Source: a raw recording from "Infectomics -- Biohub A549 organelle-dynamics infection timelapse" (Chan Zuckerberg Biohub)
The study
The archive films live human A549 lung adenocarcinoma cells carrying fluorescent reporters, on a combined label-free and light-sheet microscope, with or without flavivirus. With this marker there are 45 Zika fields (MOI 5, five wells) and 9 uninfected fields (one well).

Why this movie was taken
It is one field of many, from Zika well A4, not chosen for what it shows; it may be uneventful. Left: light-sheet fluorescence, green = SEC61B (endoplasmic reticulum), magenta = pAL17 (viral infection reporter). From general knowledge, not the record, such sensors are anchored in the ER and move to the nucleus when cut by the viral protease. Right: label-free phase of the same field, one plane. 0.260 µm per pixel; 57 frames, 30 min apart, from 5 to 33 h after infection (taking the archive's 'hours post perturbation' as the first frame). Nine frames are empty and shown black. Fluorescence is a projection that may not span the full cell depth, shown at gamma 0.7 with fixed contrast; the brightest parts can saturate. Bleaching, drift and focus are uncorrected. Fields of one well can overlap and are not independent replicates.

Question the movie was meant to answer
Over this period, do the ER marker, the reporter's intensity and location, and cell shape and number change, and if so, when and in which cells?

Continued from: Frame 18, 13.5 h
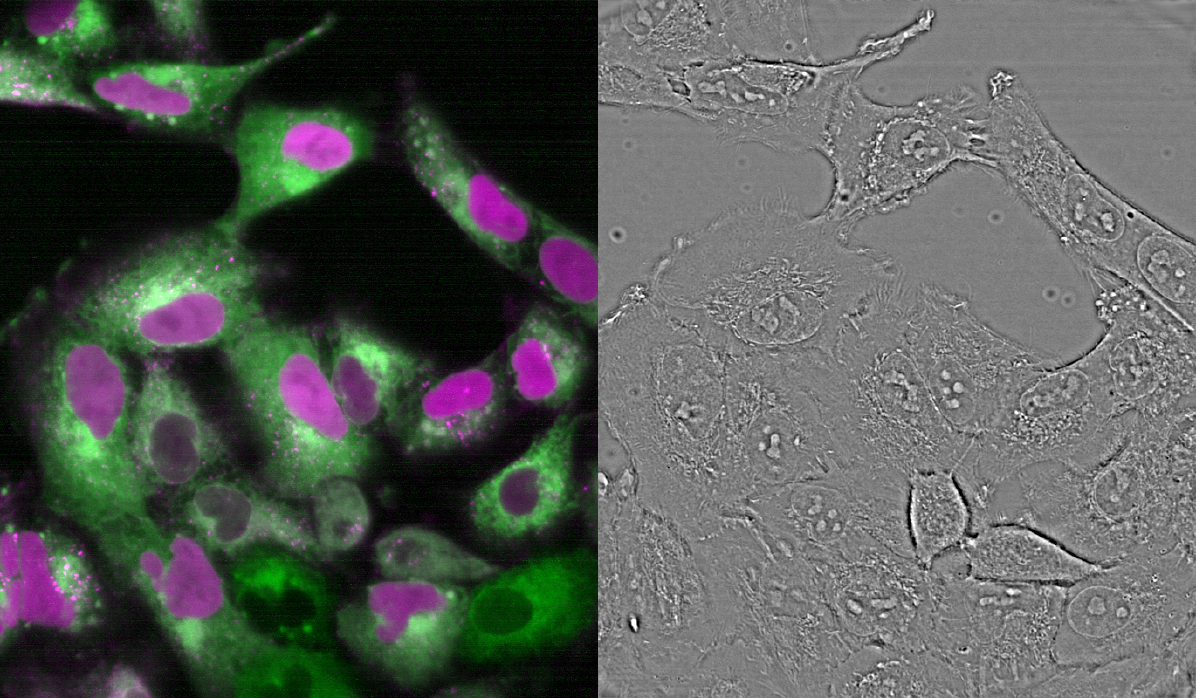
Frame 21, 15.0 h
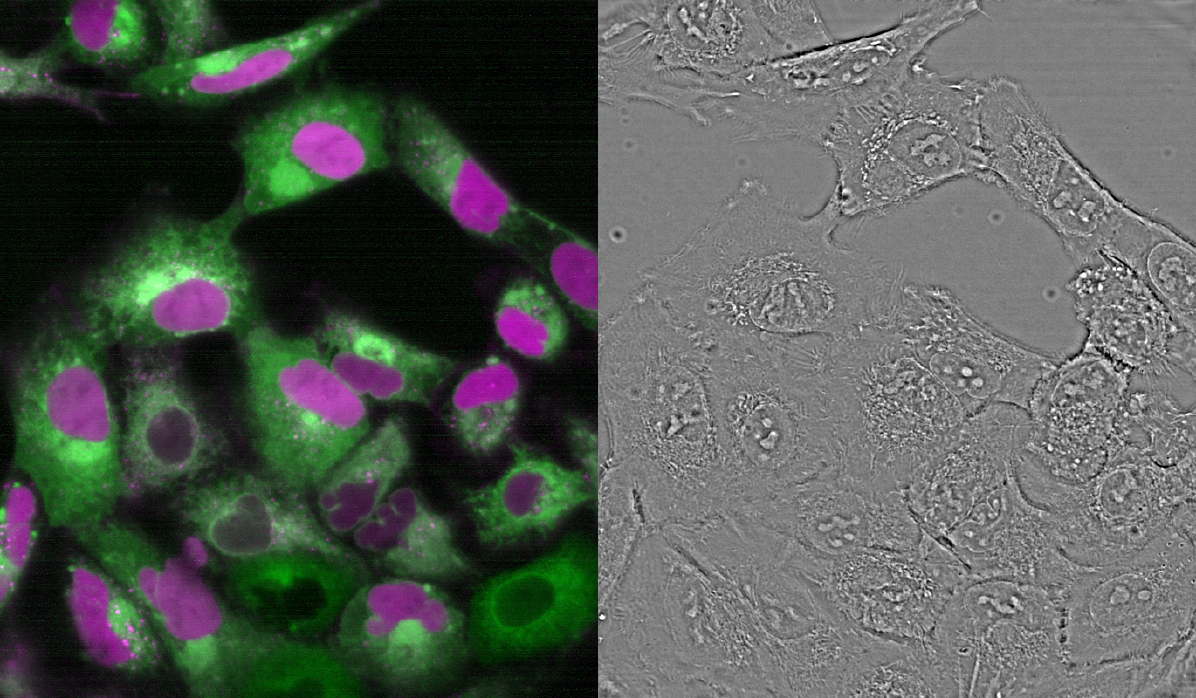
The two new cells in the lower cluster have re-entered interphase, which strengthens the case for division. By 14 h each has re-formed a nucleus, and as they flatten those nuclei become deeply lobed with SEC61B-lined clefts. pAL17 enters them only until it roughly matches the cytoplasm. Daughters in an uninfected field do the same, so envelope re-formation lets some reporter in without concentrating it.

Most undivided cells, in contrast, now hold far more pAL17 in the nucleus than around it: about 1.5-fold in the uppermost cluster cell and two- to threefold at the cluster's right and left, while their cytoplasm has faded. That is relocation, and viral cleavage is its likeliest cause. A small cell across the gap joins them late, and a few cluster nuclei remain dim.

The earlier daughters are contracting: both round up, with granular, bubbly surfaces, and their pAL17-rich nuclei are compact but still bounded. Blebbing spread from one to the other, so cortical stress or early cytopathic damage is possible; the former tip cell's recovery warns against calling it death.

In the lower cluster, a lobed nucleus progressively narrows the neck of one lobe into a small, nearly separate bud. The bud keeps its pAL17, so its envelope is probably still sealed, as in a nuclear bud or forming micronucleus.

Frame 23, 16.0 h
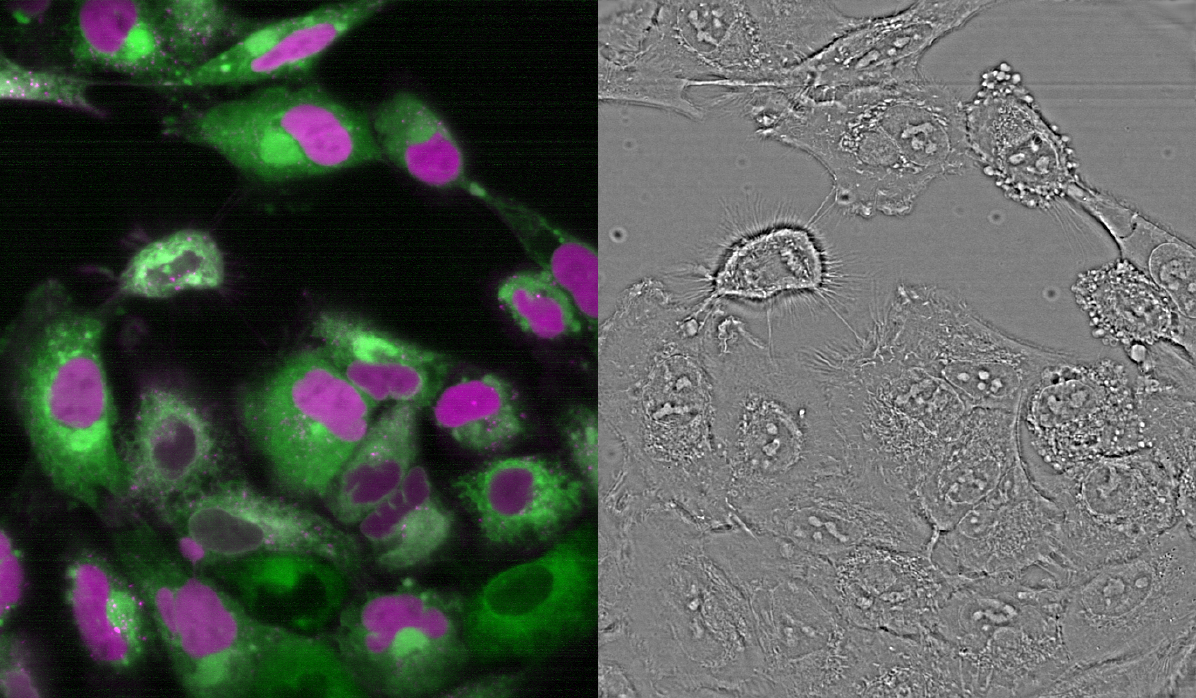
The uppermost cluster cell is entering mitosis. At 15.0 h it is spread with a pAL17-rich nucleus; by 15.5 h it has pulled in concave margins between anchored corners, and the reporter is no longer concentrated in a nucleus. SEC61B now surrounds an irregular dark zone, probably chromosomes that exclude ER. By 16.0 h the cell is refractile and ringed by retraction fibres. Envelope breakdown releasing soluble pAL17 into the cytoplasm best explains this fast loss. The reporter had built up in this nucleus over several hours of interphase, so it was already free of the ER before mitosis. If viral protease freed it, active infection did not prevent mitotic entry.

The elongated cell beside the former tip cell behaves differently: it shortens on a long tether and blebs, yet keeps its bright, bounded nucleus, as in cortical stress. The earlier daughters also stay compact and blebbed with reporter-filled nuclei, so neither shows mitotic breakdown or clear death.

In the lower cluster, the nuclear bud now lies apart from its parent nucleus with pAL17 inside, suggesting a sealed micronucleus, although a thin neck could be unresolved.

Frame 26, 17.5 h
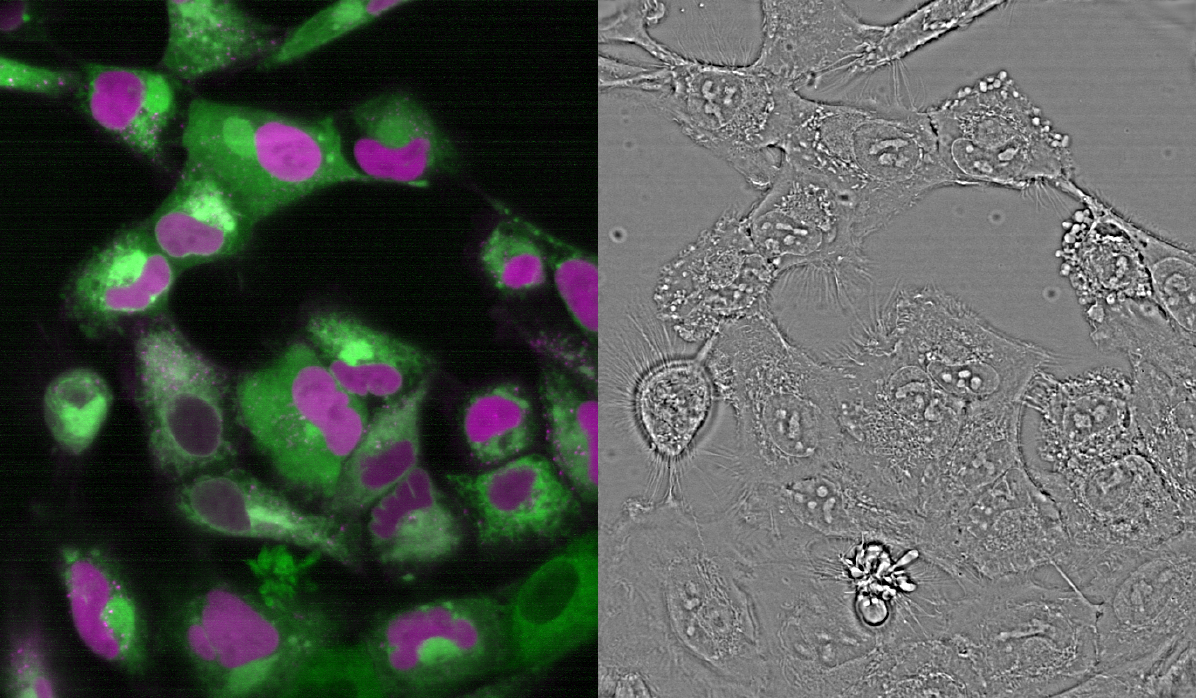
The uppermost cluster cell has completed division, which confirms its mitosis. By 16.5 h it is two cells with re-formed nuclei, already moderately rich in pAL17; as they spread by 17.5 h SEC61B gathers in a juxtanuclear mass beside each nucleus. The reporter had filled the parent nucleus before it dispersed, so its return within about an hour is re-import of a pool freed earlier, probably by viral protease. The neighbouring cell at the cluster's left edge follows, also with a reporter-rich nucleus: its pAL17 disperses by 17 h as it retracts, and by 17.5 h it is round and refractile on retraction fibres, probably in mitosis.

A lower-cluster cell that expresses SEC61B but almost no pAL17 has probably died. It blebs at 16.5 h, then collapses into a SEC61B-containing cluster of blebs by 17 h, as in apoptosis. With so little reporter, its dark nucleus says nothing about whether it was infected.

The nuclear bud is gone by 16.5 h, so it may have been drawn back through an unseen neck, or ruptured; a stable micronucleus now looks unlikely.

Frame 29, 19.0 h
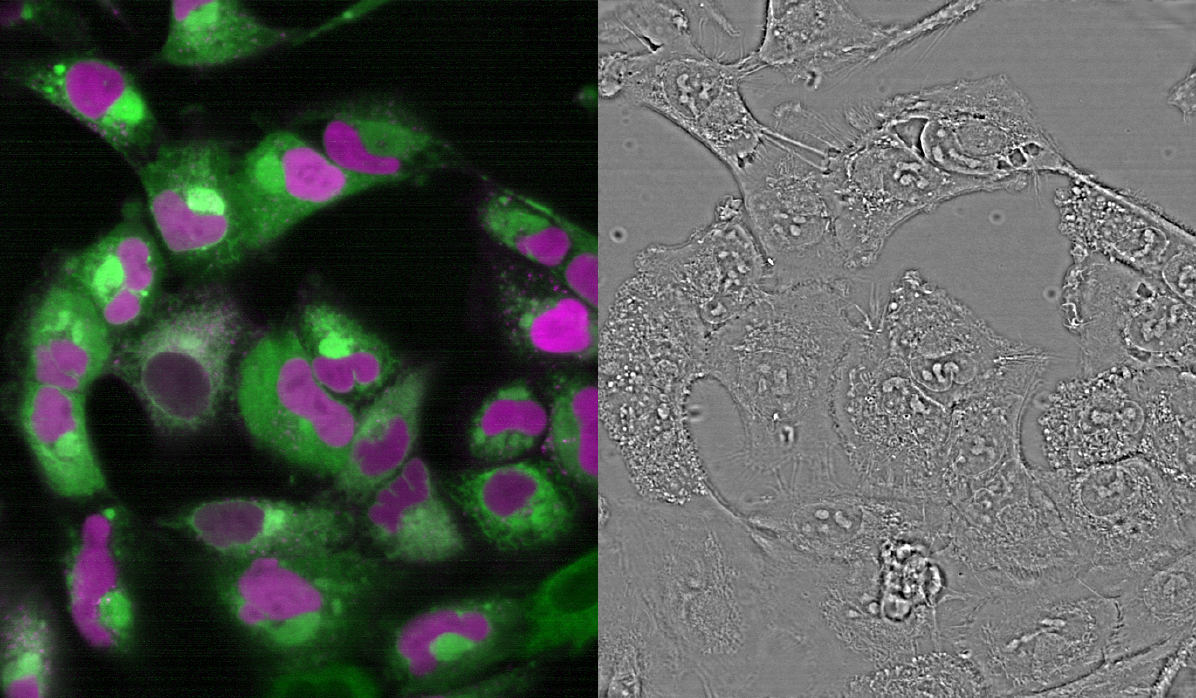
The left-edge cell has completed mitosis, and its daughters show clearly how pAL17 enters the nucleus. By 18 h it is two cells on retraction fibres, and the upper one shows a small, re-formed nucleus no brighter than its cytoplasm. By 18.5 h both nuclei hold nearly twice their cytoplasmic level, and they grow as the pair flattens, one split by a SEC61B-lined cleft. Filling after the nucleus re-forms supports active import of soluble pAL17. Uninfected daughters re-form nuclei that stay no richer than their cytoplasm, and this cell's nucleus was already reporter-rich before mitosis, so the imported pool was probably freed by viral protease. The undivided neighbour spreads but keeps a dim nucleus, so flattening alone does not cause the gain.

In the previous daughters, nuclei bend around an increasingly compact juxtanuclear SEC61B mass, and one narrows into two lobes. In other work Zika gathers ER into dense perinuclear replication compartments [PMC10754076], which this resembles, though crowding could also bend the nuclei.

The compact blebbing cell across the gap re-spreads, so its stress was reversible. The dead cell loses its SEC61B by 18.5 h and its blebs swell by 19 h, fitting secondary necrosis, though detachment from the imaged volume is possible.

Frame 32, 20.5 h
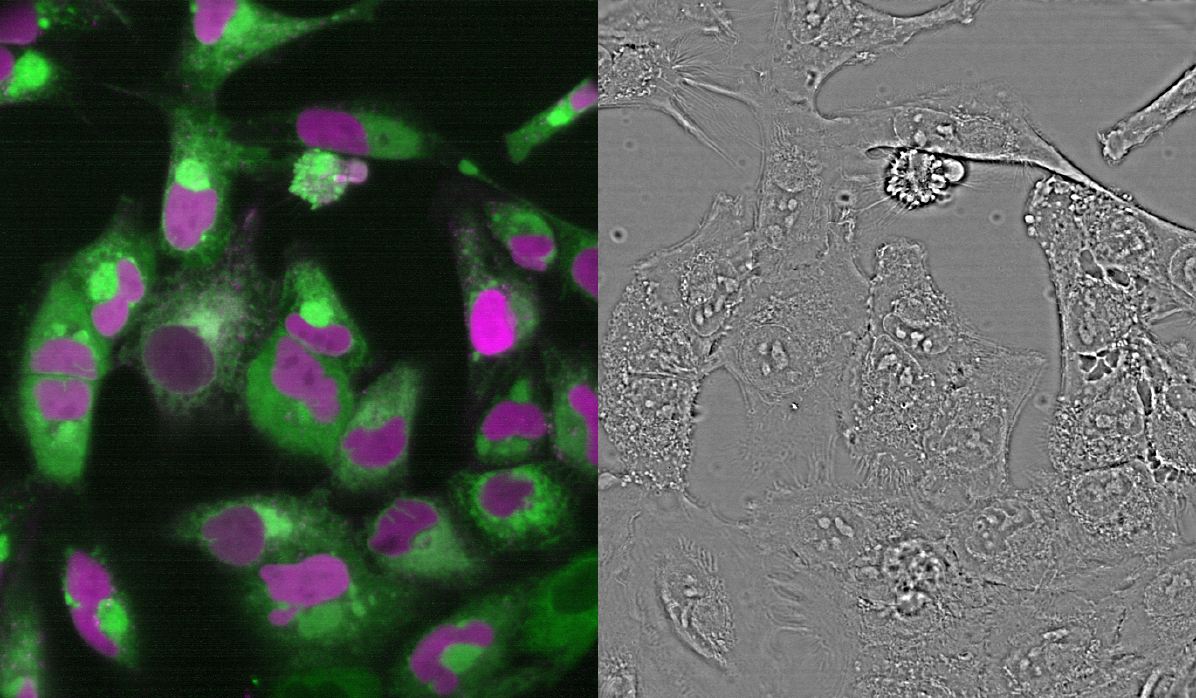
One of the paired cells bridging the top of the gap has died, this time with a reporter-rich nucleus. It is still spread, with an intact nucleus, at 19.5 h. By 20.0 h it is a shrunken ball of SEC61B-filled blebs, its pAL17 reduced to small bodies at one side and then seen in a larger bleb at 20.5 h. This rapid collapse with loss of the nuclear outline fits apoptosis; mitosis is unlikely because there is no central zone free of ER. It was among the first cells to fill its nucleus, some ten hours earlier, which is compatible with late viral killing. Many other reporter-rich cells survive, so nuclear pAL17 does not tell which cell dies next.

Its surviving partner stays spread while its crescent nucleus relaxes into a smoother oval, supporting crowding as the cause of bending. Across the gap, the cell with the brightest nucleus elongates along the free edge, so high nuclear pAL17 is compatible with continued spreading.

The long-dim cluster cell has begun to change: its nucleus rises from dimmer than its cytoplasm at 19 h to about equal by 20.5 h. A pale nucleus in the lower cluster and the two lower-cluster daughters brighten over the same hours, so late cells are joining the shift.

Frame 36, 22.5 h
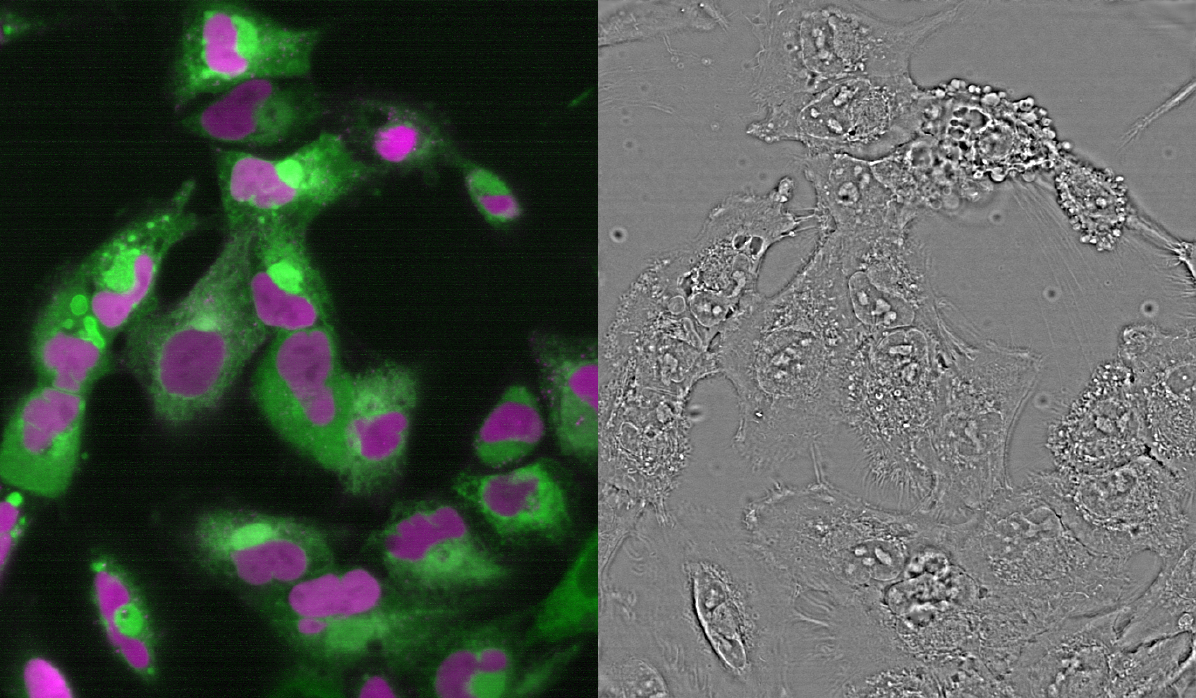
The last dim nuclei are filling with pAL17. The long-dim cluster nucleus brightens steadily and passes its cytoplasm, and a pale nucleus in the lower cluster reaches well above its own. Neither cell has divided, so mitotic import cannot explain this; delayed release of reporter by viral protease can, as in their neighbours hours before.

The cell with the brightest nucleus loses its edge adhesions. Its front becomes perforated by clear spaces at 22.0 h, and by 22.5 h it has pulled into a blebbing body with a small, still bounded nucleus. Its smaller neighbour blebs too, so cortical stress or early death is possible.

A different cell, the daughter of the uppermost cluster cell with the compact SEC61B mass, extends SEC61B-rich cytoplasm over the fading corpse from 21.0 h. The corpse is no longer distinct by 22.0 h; the cell may be engulfing it, though dispersal could look similar. The dead cell's former partner lies just above, still spread.

At the left edge, SEC61B gathers into enlarging globules beside clear vacuoles, with scattered bright dots in the cell above. ER-derived vacuolation is known in Zika infection [PMC6971992], but overexpression or stress can also cause it.

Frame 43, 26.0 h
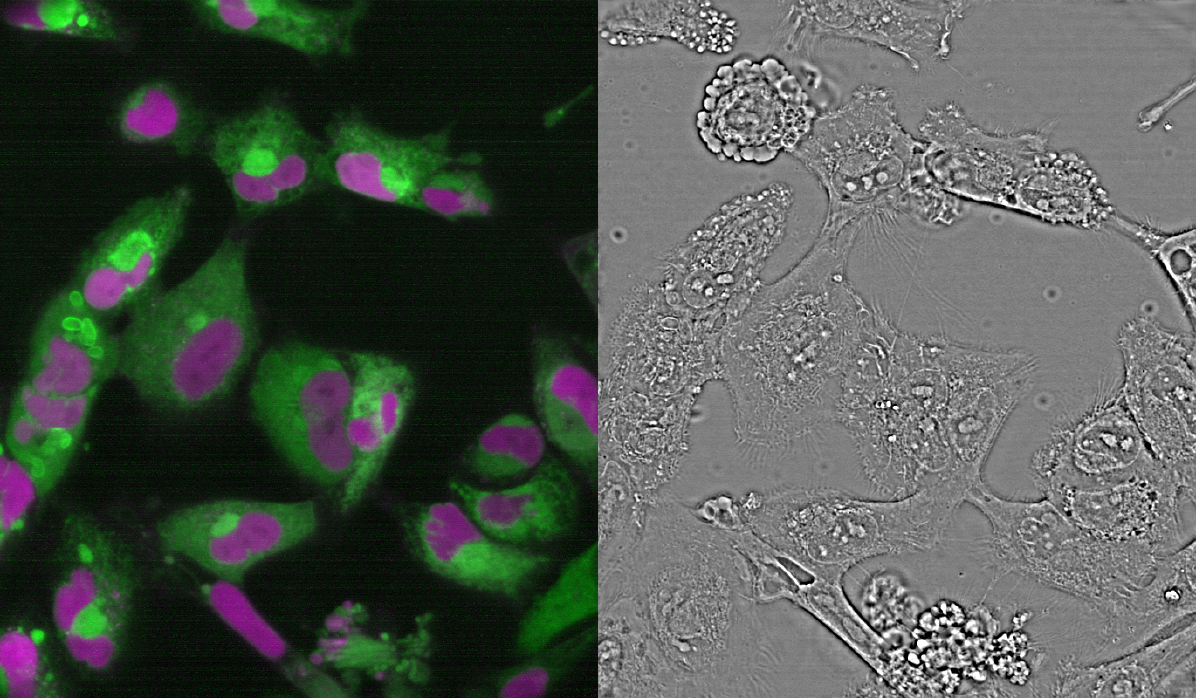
Cell loss has become more frequent, and both cells lost had reporter concentrated in the nucleus. The surviving partner of the earlier dead bridge cell loses nuclear pAL17 and SEC61B between 23.0 and 24.0 h, shrinking to a refractile remnant in phase, which fits death with membrane rupture. A lower-cluster cell with a reporter-filled nucleus collapses between 25.0 and 25.5 h into SEC61B-containing blebs, probably apoptosis.

The brightest-nucleus cell re-spreads by 24.0 h, so its contraction was reversible. Probably the same cell then crosses to the other side of the bridge and by 26.0 h is round, ringed by blebs around a bounded nucleus.

In the left-edge cell, SEC61B globules resolve into bright-rimmed ovals, favouring dilated ER compartments over solid aggregates. A central cell that stays spread forms two pAL17-rich nuclear bodies, suggesting deep lobing or fragmentation without mitotic rounding.

The long-dim cell completes its shift: its cytoplasmic pAL17 falls by nearly half, leaving the nucleus about twice as bright as its surroundings. Over the same hours its SEC61B loses its reticular texture and becomes smooth, so ER reorganisation here follows reporter relocation.

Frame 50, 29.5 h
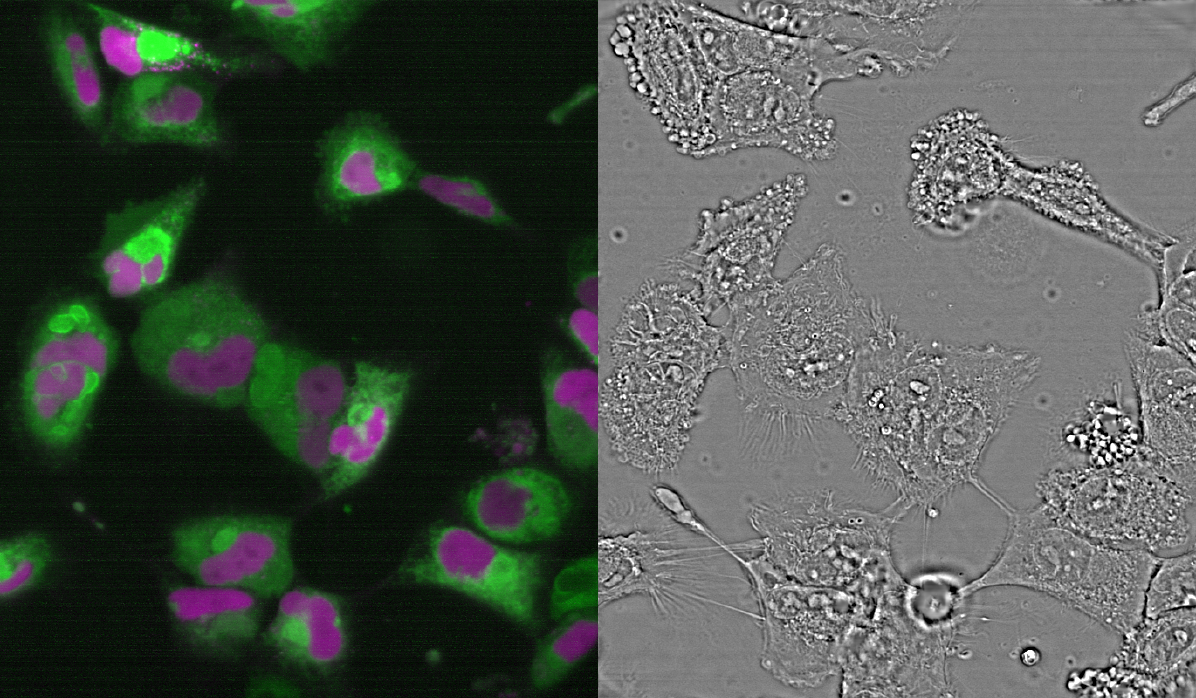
Cells are dying and recovering side by side, with pAL17 already concentrated in the nuclei of nearly all reporter-bearing cells. In the right-hand group, the uppermost of three stacked cells still has a reporter-filled nucleus at 27.0 h. By 28.0 h it has lost SEC61B and leaves a blebbed remnant with faint pAL17, fitting lytic death or late apoptosis. In contrast, the round cell ringed by blebs flattens and elongates with an intact nucleus, though blebs persist along its edge, so its recovery is only partial. The bridge parts between 28.5 and 29.0 h after its left cell migrates away on a stretched tether; the cell left behind then contracts and blebs, consistent with released tension.

In the left-edge pair, the SEC61B-rimmed ovals persist and gather into a tight group above the nuclei. The two daughter nuclei now lie pressed together, and ER-lined spurs enter the lower one. In the narrow central cell, SEC61B forms ring-like profiles and the nucleus becomes more lobed, while its broad neighbour develops faint rounded SEC61B compartments at one margin. These lasting ER changes fit viral remodelling, though overexpression could contribute. The neighbour's pale nucleus constricts; it had filled with reporter long before, and both its nuclear and cytoplasmic signals have since faded, as they do generally.

